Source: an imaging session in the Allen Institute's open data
# A running mouse turns its eye, and visual cortex sees a different stimulus

This experiment was meant to show how cortical neurons weigh motion in a small patch against motion around it. The mouse changed the experiment. It began mostly at rest, then ran almost without pause for the last 44 minutes, and as it ran its eye turned about 24° forward and stayed there. The recorded neurons of primary visual cortex began by looking at the patch and ended up looking past it.

The shift probably placed the sites in two higher visual areas over the patch instead. There, some cells responded only when the patch was alone, and a few responded best when patch and surround moved against each other. The eye's jumps also left a mark of their own: with the screen black, every one was followed by a burst of activity across visual cortex.

## The circuit and the experiment

A visual cortical neuron is driven from a limited part of the retina, its receptive field, and is modulated by what lies around it. Comparing the two regions helps separate a moving object from the image motion that the animal causes itself. In the mouse, primary visual cortex (V1) feeds a ring of higher areas, among them the lateromedial (LM), posteromedial (PM) and rostrolateral (RL) areas.

Excitatory neurons carrying the calcium indicator GCaMP6f were imaged in all four areas at once, for 69 minutes, in one four-month-old male. Each area had an upper plane about 170 µm deep, in layer 2/3, and a deeper plane at 263–285 µm. There were 676 cells: 196 in V1, 140 in LM, 132 in PM and 208 in RL. Activity is given as percentage change in fluorescence (ΔF/F), or as the rate of transients, the large calcium events that probably mark bursts of spikes. The neuropil, the mesh of axons and dendrites between cells, reports pooled local activity.

The mouse was head-fixed on a disc and had no task. It saw small gratings that mapped receptive fields, then large gratings, a grey screen and two minutes of black screen. Then came 2,024 one-second trials of bright dots moving on black. The dots filled the screen, or only a central patch roughly 25° wide, or moved one way in the patch and another way in the surround. All, 60% or none of them shared a direction, a property called coherence. Stray light from the large dot fields, about 2% ΔF/F, is not counted as a response. Apart from the comparisons across eye positions, dot responses below come from the 1,763 trials of steady running.

## Running carries V1's receptive fields off the patch

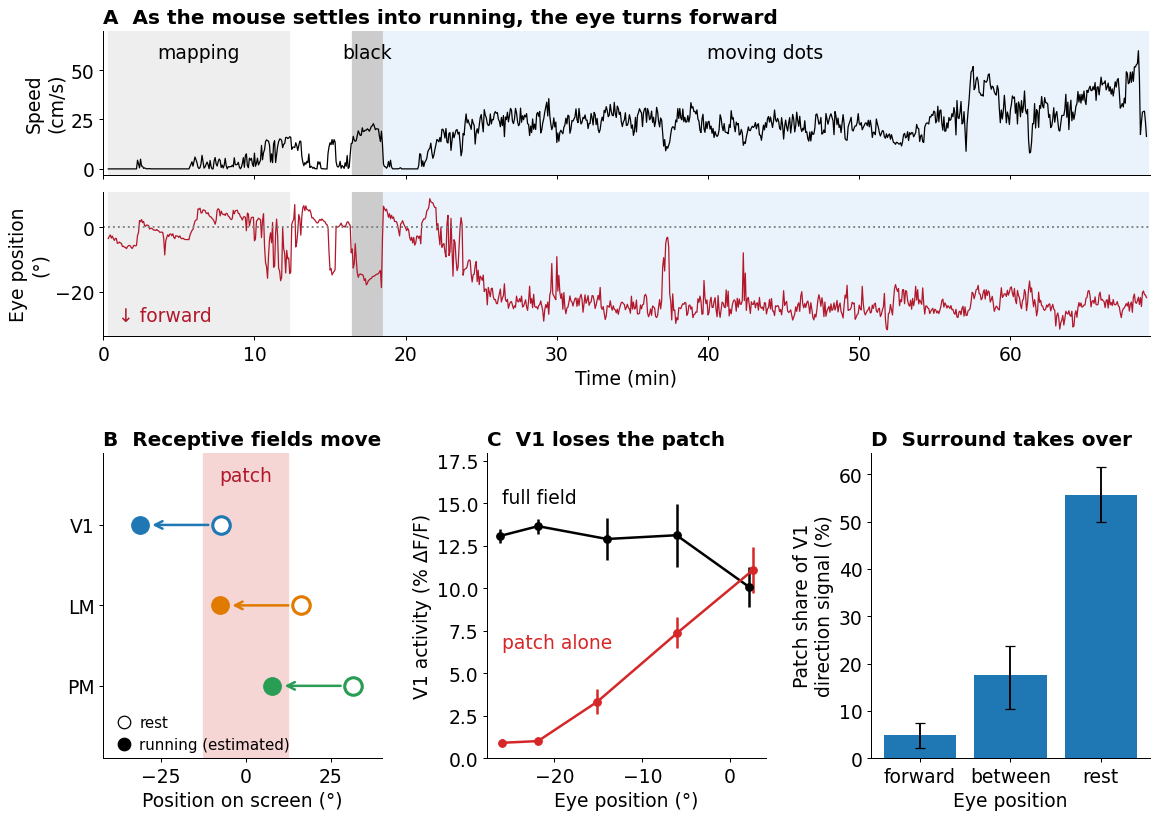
During steady running, at a median of 25 cm/s, the eye sat far forward of its resting position (panel A). It was held there by rapid jumps, or saccades, with slow backward drift in between. Saccades rose from about 5 per minute during mapping to 22 per minute, and 88% of them went forward. Dots were not needed: running in front of the black screen brought the eye 15° forward.

Receptive fields travelled with the eye. During mapping, 123 of 161 cells with a receptive field were better described in the eye's coordinates than in the screen's. That displacement also gives the scale for eye position, which puts the full turn between about 20° and 32°. At rest, the V1 site looked 7° in front of the patch centre, and the LM and PM sites 16° and 32° behind it. Running should have moved V1 to about 31° in front, well outside the patch, and brought LM and PM to within about 8° of its centre (panel B).

V1 behaved accordingly (panel C). With the eye at rest, the patch alone drove it as well as the whole screen did, to about 10% ΔF/F. With the eye forward, activity during the patch fell to 1%, while full-field activity was 13%. When patch and surround disagreed, the patch supplied 56% of V1's direction signal with the eye at rest and only 5% with it forward (panel D).

This could be mistaken for an effect of running on the cortex itself, or for habituation. But at the same mean speed of 15 cm/s, activity during the patch was 11% with the eye at rest (12 trials) and 1% with it forward (63 trials). Later in the session, on 17 trials when the eye swung partway back, it recovered to 6%. The matching prediction for LM and PM was less clearly met. They were more active during the patch with the eye forward, but their overall gain tracked elapsed time better than eye position. Patch-driven cells in PM tripled their response as the eye turned, whereas those in LM doubled theirs between the two halves of the run with no further turn.

Running is known to weaken surround suppression in V1, in experiments where eye movements averaged only about 4° (Ayaz et al., 2013). Here a much larger change in what V1 reported needs no explanation beyond geometry. Why the eye turned is unknown. Saccades in head-fixed mice accompany attempted head turns (Zahler et al., 2021), so one guess is that this mouse was persistently steering on its disc.

## Most patch cells in LM and PM are shut down by a surround

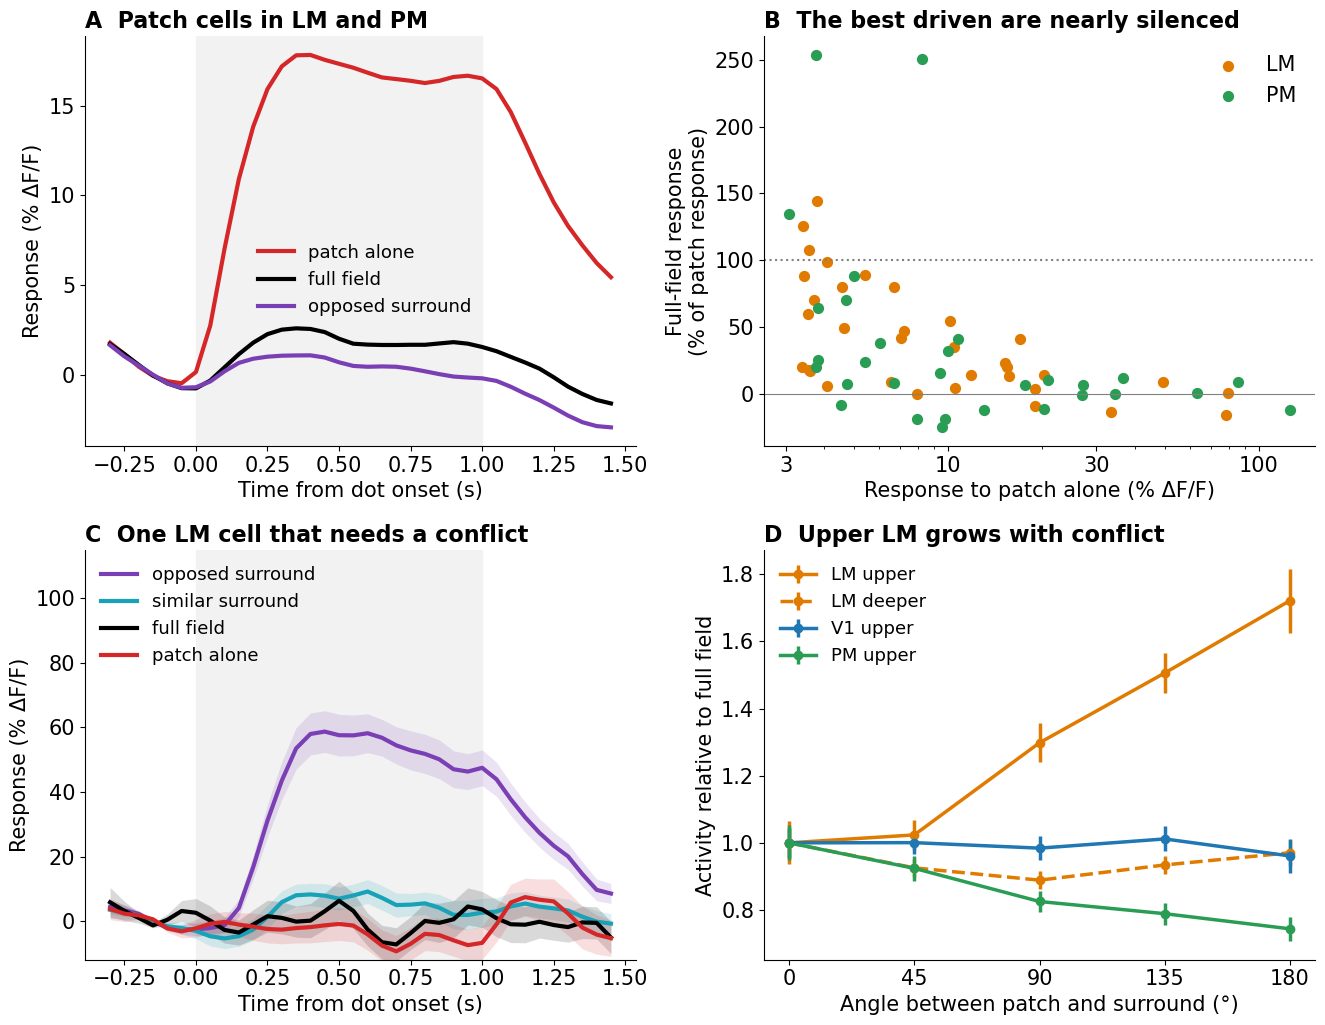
The patch alone drove 64 of the 272 cells in LM and PM, while about 60 others responded to the full field and not to the patch. On trials not used to pick them, the patch cells averaged about 17% ΔF/F to the patch and 2% to the full field, although the full field also put moving dots in the same place (panel A). Thirty-eight of the 64 lost more than three quarters of their response, and only six preferred the full field. The ten most strongly driven cells, which supplied about 60% of the patch response, each kept 11% or less (panel B).

The suppression did not depend on the surround agreeing with the patch. Incoherent dots suppressed about as well as coherent ones. A surround moving the opposite way, which should make the patch stand out, gave no relief and left a response of under 1%. The best driven of these cells seem to need an empty background.

Suppression was also fast. The gap between patch and full-field responses was half developed by about 0.13 s. The pupil ended up half as wide again on the dimmer patch trials, but it had not yet diverged at 0.1 s, so it cannot have started the effect. Suppression held during slower and faster running, and in both halves of the run.

A likely mechanism is inhibition that pools over space and over directions. In V1, somatostatin interneurons are known to supply surround suppression (Adesnik et al., 2012). Inhibitory cells were not recorded here, and the full field also delivered much more light, so part of the effect could arise as early as the retina.

## A few LM cells respond to conflicting motion

A largely different set of cells did what the patch cells did not. Eighteen LM cells (13%) responded more when patch and surround differed by 135–180° than when they differed by 45°, where about one would be expected by chance. The cell in panel C is one of the clearest. It was nearly silent for the patch alone and for uniform motion, but fired when a forward-moving patch sat in a backward-moving surround.

On trials not used to pick them, such cells averaged about 46% ΔF/F for their best opposed pairing, though the median cell gave only a third of that. They averaged about 20% when patch and surround nearly agreed, 12% for uniform motion and nothing for the patch alone.

In the upper LM plane, total activity climbed with the angle between the two motions, reaching 72% above the uniform level at 180° (panel D). This is a real interaction. The 135° and 45° trials contained the same patch directions and the same surround directions, only paired differently, yet activity was 47% higher at 135°. The advantage of opposed motion was 2.2-fold with fully coherent dots and 1.2-fold at 60% coherence. Running speed and eye position were nearly identical across these trials.

The signal was not a general property of the area. Three cells supplied about two thirds of the effect in upper LM, and 15 LM cells preferred agreement, 12 of them in the deeper plane. Upper PM went the other way, falling by 26% at 180°. V1 was flat, but it was looking elsewhere, so this session cannot say whether V1 computes the same thing.

The conflict signal took about 0.3 s to reach half its size, more than twice as long as suppression in the patch cells. That delay would fit a recurrent computation or a slow build-up of firing. One guess is that these cells sit on the patch border and combine opposite direction preferences from its two sides. The signal might also be inherited, since excitatory neurons in the superficial superior colliculus are boosted by an opposed surround (Barchini et al., 2018).

## The background dominates, and few cells prefer forward motion

When both regions moved, the cortex mostly reported the surround, which covered nearly the whole screen. Across V1, LM and PM, 59% of cells were tuned to its direction. Which of four surround directions had been shown could be read from a single trial with 93% accuracy in V1, 79% in LM and 76% in PM. The patch direction was read correctly on only 14–18% of those trials, barely above the 13–14% available by guessing. Shown alone, it was read on 33% of trials in LM and 27% in PM.

Front-to-back motion, the flow that forward running normally produces, was favoured over its reverse. Of 275 cells tuned to the surround, 91 preferred it and 40 preferred the reverse, although deeper V1 showed no such bias. The other 144 preferred upward or downward motion, so the imbalance was at least as much a shortage of cells preferring forward motion. Of 39 LM and PM cells tuned to the direction of the lone patch, 32 preferred motion within 45° of front-to-back. Shared neuropil may inflate this: with it removed as fully as possible, the count was 23 of 36, still above chance. The bias could reflect wiring matched to self-motion, or dots entering the receptive fields from one edge.

Most cells did not need fully coherent motion. Tuned V1 cells already averaged 16% ΔF/F to incoherent dots, and levelled off at about 30% once 60% of the dots moved their way. The average of tuned PM cells kept climbing, from 3% to 6% to 12% across the three coherence levels. But five cells supplied that last step, and the median PM cell, like the median V1 cell, gained almost nothing beyond 60%. One guess is that those few pool motion over a wide area, while most cells respond to any suitable local motion.

## On a black screen, saccades set off the cortex

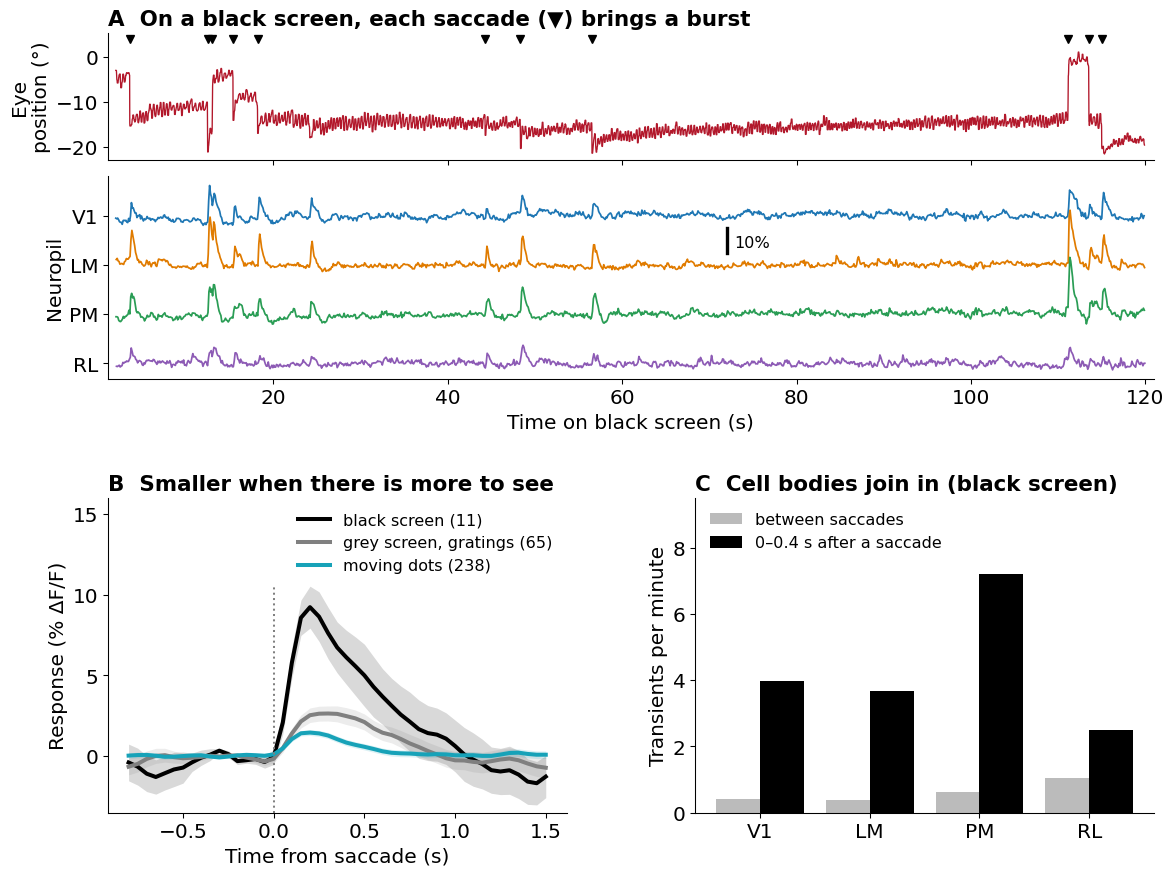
During the two minutes of black screen the mouse ran steadily, and the pooled activity of visual cortex was almost flat except when the eye jumped. The pupil was too wide to follow, so the jumps were read from a reflection on the cornea. All 11 detected saccades were followed by a burst (panel A). The only other clear burst coincided with a smaller jump of the eye. The neuropil signal peaked after about 0.25 s, rising by 7–11% in V1, LM and PM and by 4% in RL.

Cell bodies took part (panel C). In V1, LM and PM, transients rose from 0.46 to 4.8 per cell per minute in the 0.4 s after a saccade. Those moments made up 4% of the time and held 28% of the transients. The rise was about twentyfold in the upper planes and fourfold in the deeper ones, largely because the deeper cells were three times as busy between saccades. About 21% of cells responded individually, or 7% under the harshest removal of neuropil. Strides with a similar speed profile but no saccade produced nothing, which argues against a simple jolt of the brain.

The surprise is that saccades did least when there was most to see (panel B). For jumps of similar size, about 9–11°, the mean response was 6.8% ΔF/F on black, 2.2% on grey or during gratings, and 1.0% during the dots. The same ordering held among the interleaved dot trials, with 2.9% during the lone patch and 0.8% during large fields. Frequent saccades did not simply wear the response out, since those that followed a pause of four seconds were no more effective during the dots.

V1 is known to receive a non-visual saccade signal from the pulvinar nucleus of the thalamus. It enters the superficial layers and survives silencing of both retinas (Miura and Scanziani, 2022). That input is the probable source here, and a guess is that ongoing visual drive recruits inhibition that damps it. Cells that responded to saccades were about as likely as others to be selective among dot stimuli (68% against 72%), in line with a large survey (King et al., 2023). A black monitor is not total darkness, however, and a dilated eye sweeping over faint edges could contribute.

## The RL site follows the body more than the screen

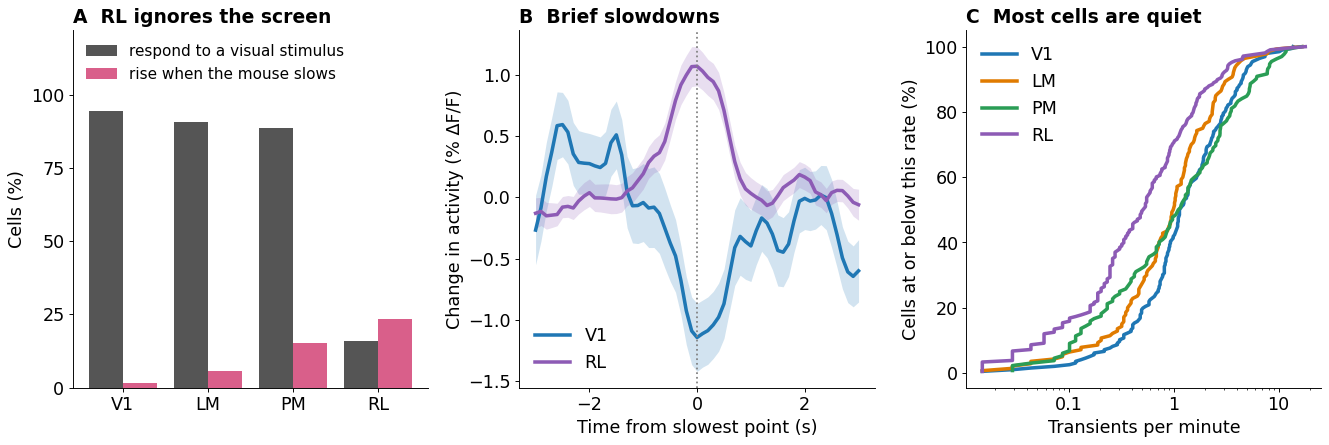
About nine in ten cells in V1, LM and PM passed at least one of several tests for a visual response. In RL only 16% did, some of them by chance (panel A). Just four of its 208 cells had a mappable receptive field, and 5% distinguished among the dot stimuli, against 67–76% elsewhere. Low activity does not explain this. Among cells with more than one transient a minute, the figures were 16% in RL and 77–87% elsewhere.

RL cells did respond to movement. On the grey screen their transient rate nearly tripled with running, from 0.45 to 1.3 per minute. Yet within the long run they were most active at low speeds, falling from 1.4 per minute at 10–15 cm/s to 0.85 above 40 cm/s. Around 198 brief slowdowns, 24% of RL cells increased their activity, against about 15% in PM and 2% in V1, whose mean activity dipped (panels A and B). The effect was modest, a 25% rise in RL transients, and it halved when slowdowns with a backward saccade were left out.

RL lies between visual and whisker cortex and carries aligned maps of both senses (Matsumoto et al., 2025). These cells may therefore signal touch or changes of posture as the mouse brakes. Their receptive fields may also have lain off the screen, or the site may have been at the area's non-visual edge. The result describes this site and should not be extended to all of RL.

## Rare events, suppressed cells and silent cells

Large events were rare in every area (panel C). The median cell produced 0.9 transients per minute, each about 110% ΔF/F high and half a second wide. The busiest tenth of cells produced 43% of all transients, while 11% of cells produced fewer than ten in the whole session. A full-field trial evoked a transient in about 6% of V1 cells and 3–4% of LM and PM cells. Even in its preferred direction, the median tuned cell produced one on only 6% of trials. Yet V1's transients alone gave the surround direction on about 85% of trials. The smaller signals between transients, which may include some neuropil, gave it on about 75%.

Dots were a much better stimulus for these V1 cells than large gratings. They evoked 2.3 transients per cell per minute during running and 1.4 at rest, against 0.6 for the gratings and under 0.5 for a grey screen. Large uniform gratings probably recruit strong surround suppression, though cells active during the long dot block were also the likeliest to be found.

Activity fell during large dot fields in 45 cells (7%), most often in PM (14%). Thirty-seven of them rose again when the dots vanished. Many may be cells that respond to darkening and then decay through the next trial. Only 17 were also less active than during the lone patch, which is better evidence of real inhibition.

In all, 214 cells (32%) responded to nothing shown, and 175 of those were in RL. About half of the 214 were related to running or saccades. That leaves 111 cells, one in six, whose activity followed nothing that was measured.

